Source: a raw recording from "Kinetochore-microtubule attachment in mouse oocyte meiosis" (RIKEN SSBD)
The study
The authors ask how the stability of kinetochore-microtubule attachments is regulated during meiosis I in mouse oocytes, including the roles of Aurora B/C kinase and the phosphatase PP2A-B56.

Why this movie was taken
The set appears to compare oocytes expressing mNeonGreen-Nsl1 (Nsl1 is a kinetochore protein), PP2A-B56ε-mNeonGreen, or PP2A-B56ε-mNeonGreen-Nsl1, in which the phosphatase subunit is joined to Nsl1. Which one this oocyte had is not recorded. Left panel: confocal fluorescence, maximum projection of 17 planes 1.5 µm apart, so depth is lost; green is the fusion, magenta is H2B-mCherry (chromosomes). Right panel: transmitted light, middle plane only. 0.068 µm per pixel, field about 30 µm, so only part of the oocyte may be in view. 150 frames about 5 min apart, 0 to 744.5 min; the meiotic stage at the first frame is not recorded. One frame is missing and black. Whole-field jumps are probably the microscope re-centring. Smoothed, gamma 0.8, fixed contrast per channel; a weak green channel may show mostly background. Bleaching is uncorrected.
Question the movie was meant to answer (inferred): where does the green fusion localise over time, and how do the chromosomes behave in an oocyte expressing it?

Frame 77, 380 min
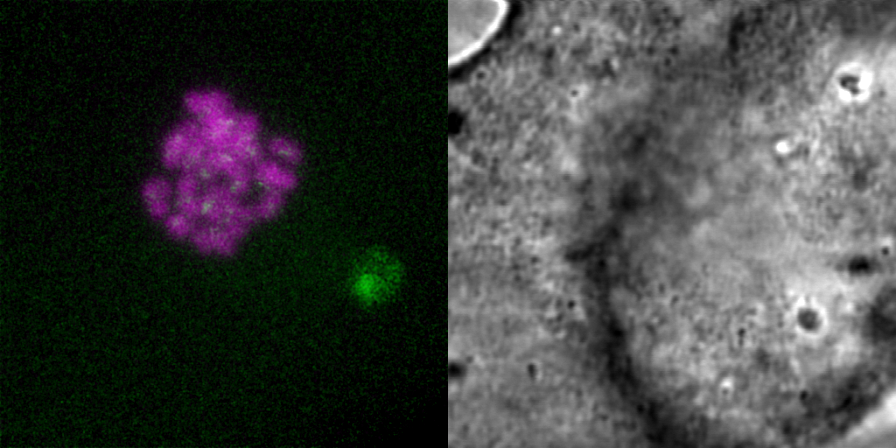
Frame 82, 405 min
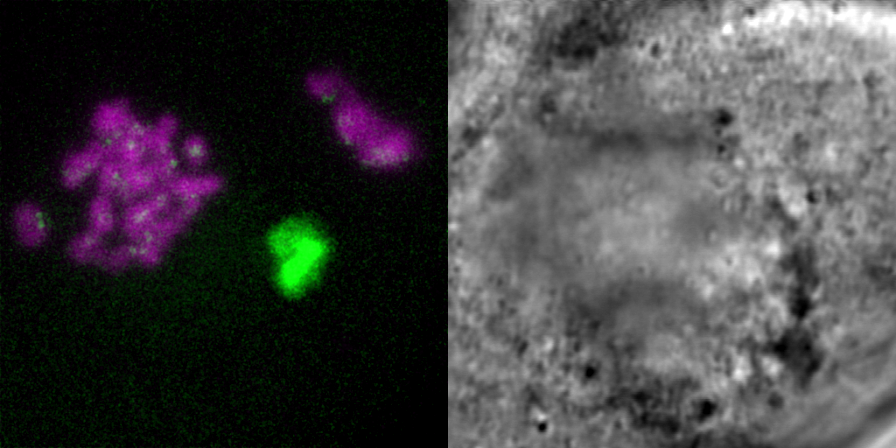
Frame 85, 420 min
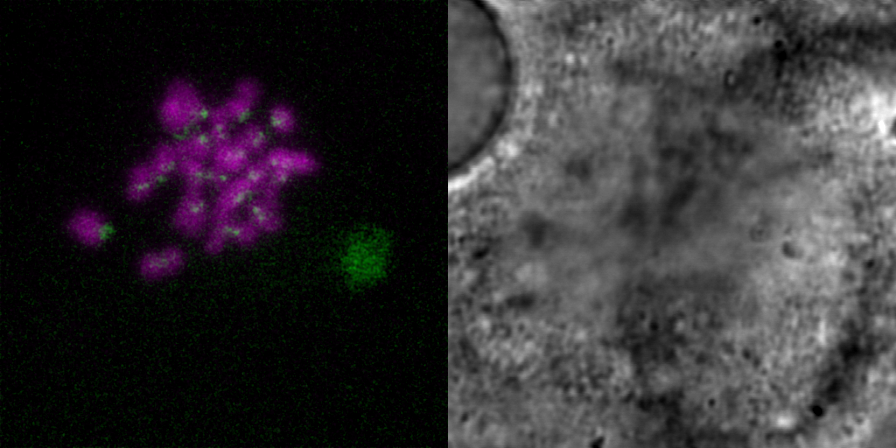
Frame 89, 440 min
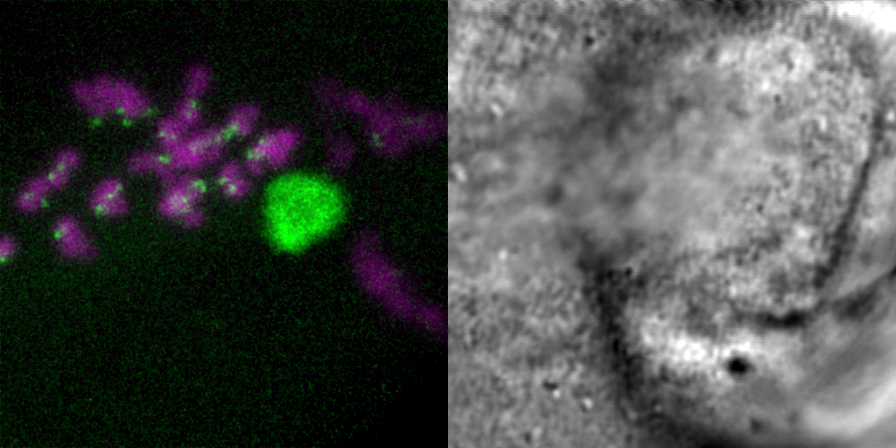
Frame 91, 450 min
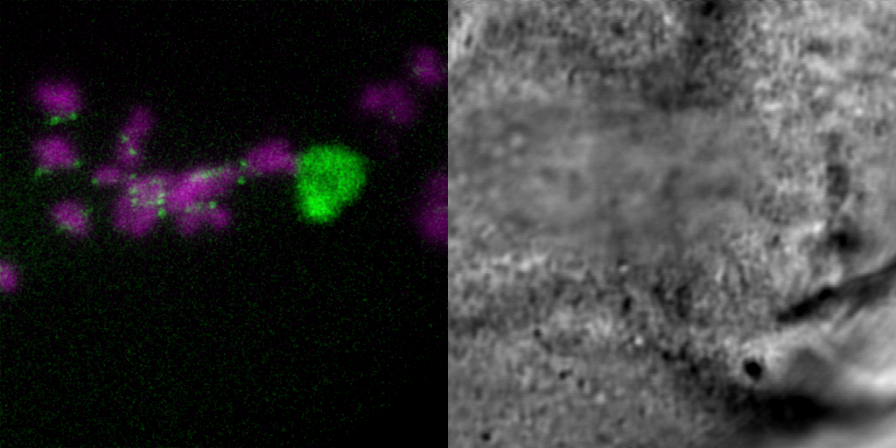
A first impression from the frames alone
Fusion streaks condense into a very bright body about 5 µm wide that is solid at 425-450 min and ring-like at 510-550 min. Frames: patchy streaks without H2B-mCherry lie between the sets at 340 min and condense into a compact body by 355-360 min, far brighter than any kinetochore. It looks like a filled disc about 5 µm wide at 425-450 min and an open ring at 510-550 min. It outlasts anaphase by over 3 h. Established: PP2A-B56 can act at the central spindle, and mouse meiotic midbodies have ring and cap structures. Inference: a midbody recruiting a B56ε-containing fusion, either viewed from changing angles or really changing from cap or disc to ring; a hollow aggregate remains possible. It also hints at the construct's identity.

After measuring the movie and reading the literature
Kinetochore-tagged fusion also fills the meiotic midbody
In two of three mouse oocytes filmed dividing, a green protein that had marked the chromosomes' attachment points faded there while a very bright green plug formed at the cell-division bridge and later looked hollow; the third oocyte, whose green protein was fainter and more diffuse, showed no plug.

Three tests the full claim needs cannot be run here: a midbody marker, the identity of each construct, and separate z-planes. What follows is therefore a well-seen pattern with an inferred identity.

In two of three oocytes that divide on film, the fusion gathers between the separating chromosomes and becomes the brightest object in view. In the main movie homologues part at about 330 min; bars without histone lie between the sets by 340-345 min and have fused by 355 min. Off-chromosome signal reached 3446 units at frame 72; the detector reads 369-426 before anaphase from protruding kinetochores, so the rise is about eightfold. The body is last seen nearly 4 h after anaphase, with gaps. Movie 150211_L7 repeats patches, body and ring.

I read it as the midzone maturing into the meiotic midbody. Published MKLP1 imaging in mouse oocytes shows the same place and times.

Kinetochores fade meanwhile: median peak 134 to 50 in the main movie, 187 to 42 in 150211_L7, with chromosome red unchanged. This does not prove a handover. The oocyte without a body, 150118_L4, also loses its kinetochore spots, and the body holds more signal than all kinetochores did.

The first reader credited B56ε. That one negative oocyte has weak spots on diffuse spindle haze, as expected of B56ε alone, and no bars. Main-movie bars pasted into its midzone were found at 0.37 brightness, matching its dimmer kinetochores, but not reliably at 0.25. So recruitment as strong as in the main oocyte is excluded there; weaker recruitment is not. With one negative and unrecorded constructs, a role for Nsl1 is only somewhat favoured, and Nsl1 cannot be told from B56ε-Nsl1. Movie 150227_L4 was not seen to divide.

Disc and ring are both real appearances. A filled outline of about 6 by 5.5 µm precedes a similar outline with a dark centre (core/peak 1.0 versus 0.47). Yet the core ratio fell to 0.81 and rose to 0.97 before the gap, every ring frame is clipped, and in 150211_L7 crescent turns to ring within 20 min. Loss of the cap and changed view are equally likely. Maximum projection, z-clipping and saturation could produce the disc/ring difference and the apparent gaps; they could not produce a midzone body in two oocytes.

Mechanism is untested. Prc1, held at mouse oocyte kinetochores by Ndc80, moves to the midzone in anaphase; worm B56 uses the central spindle; overexpression trapping remains open. KIFC3 and Kif2a already show centromere-to-midbody movement (abstracts). What is left as new is this cargo; I found no report of it, but the source paper was not accessible.

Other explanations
1. B56ε recruits the fusion (first reader), 0.25. For: worm oocyte B56 concentrates at the anaphase central spindle; KIF4A binds B56 (abstract); either positive oocyte may be B56ε-Nsl1. Against: the putative B56ε-only oocyte lacks it, 0 of 1, within the detection limit above.
2. Overexpressed fusion trapped in a dense midbody, 0.3 (may act together with the main explanation). For: body signal (3446) exceeds pre-anaphase kinetochore signal (about 1600-1900), so soluble protein must add (backgrounds differ). Against: starts as discrete bars; the diffuse fusion of the negative oocyte is not trapped.
3. Aggregate or debris, 0.04. Against: position, timing and repetition in 2 of 3 dividing oocytes.
4. Ring is only a changed view of one bowl or annulus, 0.5. For: in 150211_L7 a crescent (5.8 x 2.6 µm) becomes a 5.8 x 4.8 µm ring within 20 min; main core ratio is not monotonic. Against: the same near-circular outline is filled earlier in the main movie.

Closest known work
Nearest, opened: PMC10654508. Mouse oocyte meiosis I midbody; MKLP1-GFP at midzone from anaphase I, cap by 1 h, cap gone by 2:20. Same: place, time, cap/ring. Different: centralspindlin, not an Nsl1 or PP2A-B56 fusion. It also reports cap loss when division is forced symmetric. What is left as new: this cargo.
PMC7253481 (opened): Prc1 at mouse oocyte kinetochores via Ndc80, then at anaphase I midzone. Different: Prc1, not Nsl1.
PMC7787666 (opened): C. elegans B56 at the meiotic central spindle via BUB-1. Different: species, untethered.
PMC13336412 (opened): MIS12 in mouse oocytes; no midbody, midzone or central-spindle passages returned.
PMC7072534 (opened): PP2A-B56 review; nothing on midbody in passages returned.
PMC10979585, PMC5171826 (abstracts only): KIFC3 and Kif2a move from centromere regions to the telophase I midbody in mouse oocytes.
PMC7108865 (abstract only): B56 binds KIF4A.

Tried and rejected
Direct kinetochore-to-midzone transfer: not kept, because the negative oocyte's kinetochores fade too and body signal exceeds kinetochore signal. Zero midzone baseline: not kept (369-426 from protruding kinetochores at frames 65-67). Steady hollowing: not kept (0.81 then 0.87, 0.97). Disassembly at 77-81: rejected, returns at full strength. Absolute brightness between movies: rejected, contrast set per movie; pasting test done at several scales instead. Scale-0.25 pasting shows the negative is limited; the later pasting lines (main 72 at low scale, frame 87) were cut off in a check. Telling Nsl1 from B56ε-Nsl1: not possible.

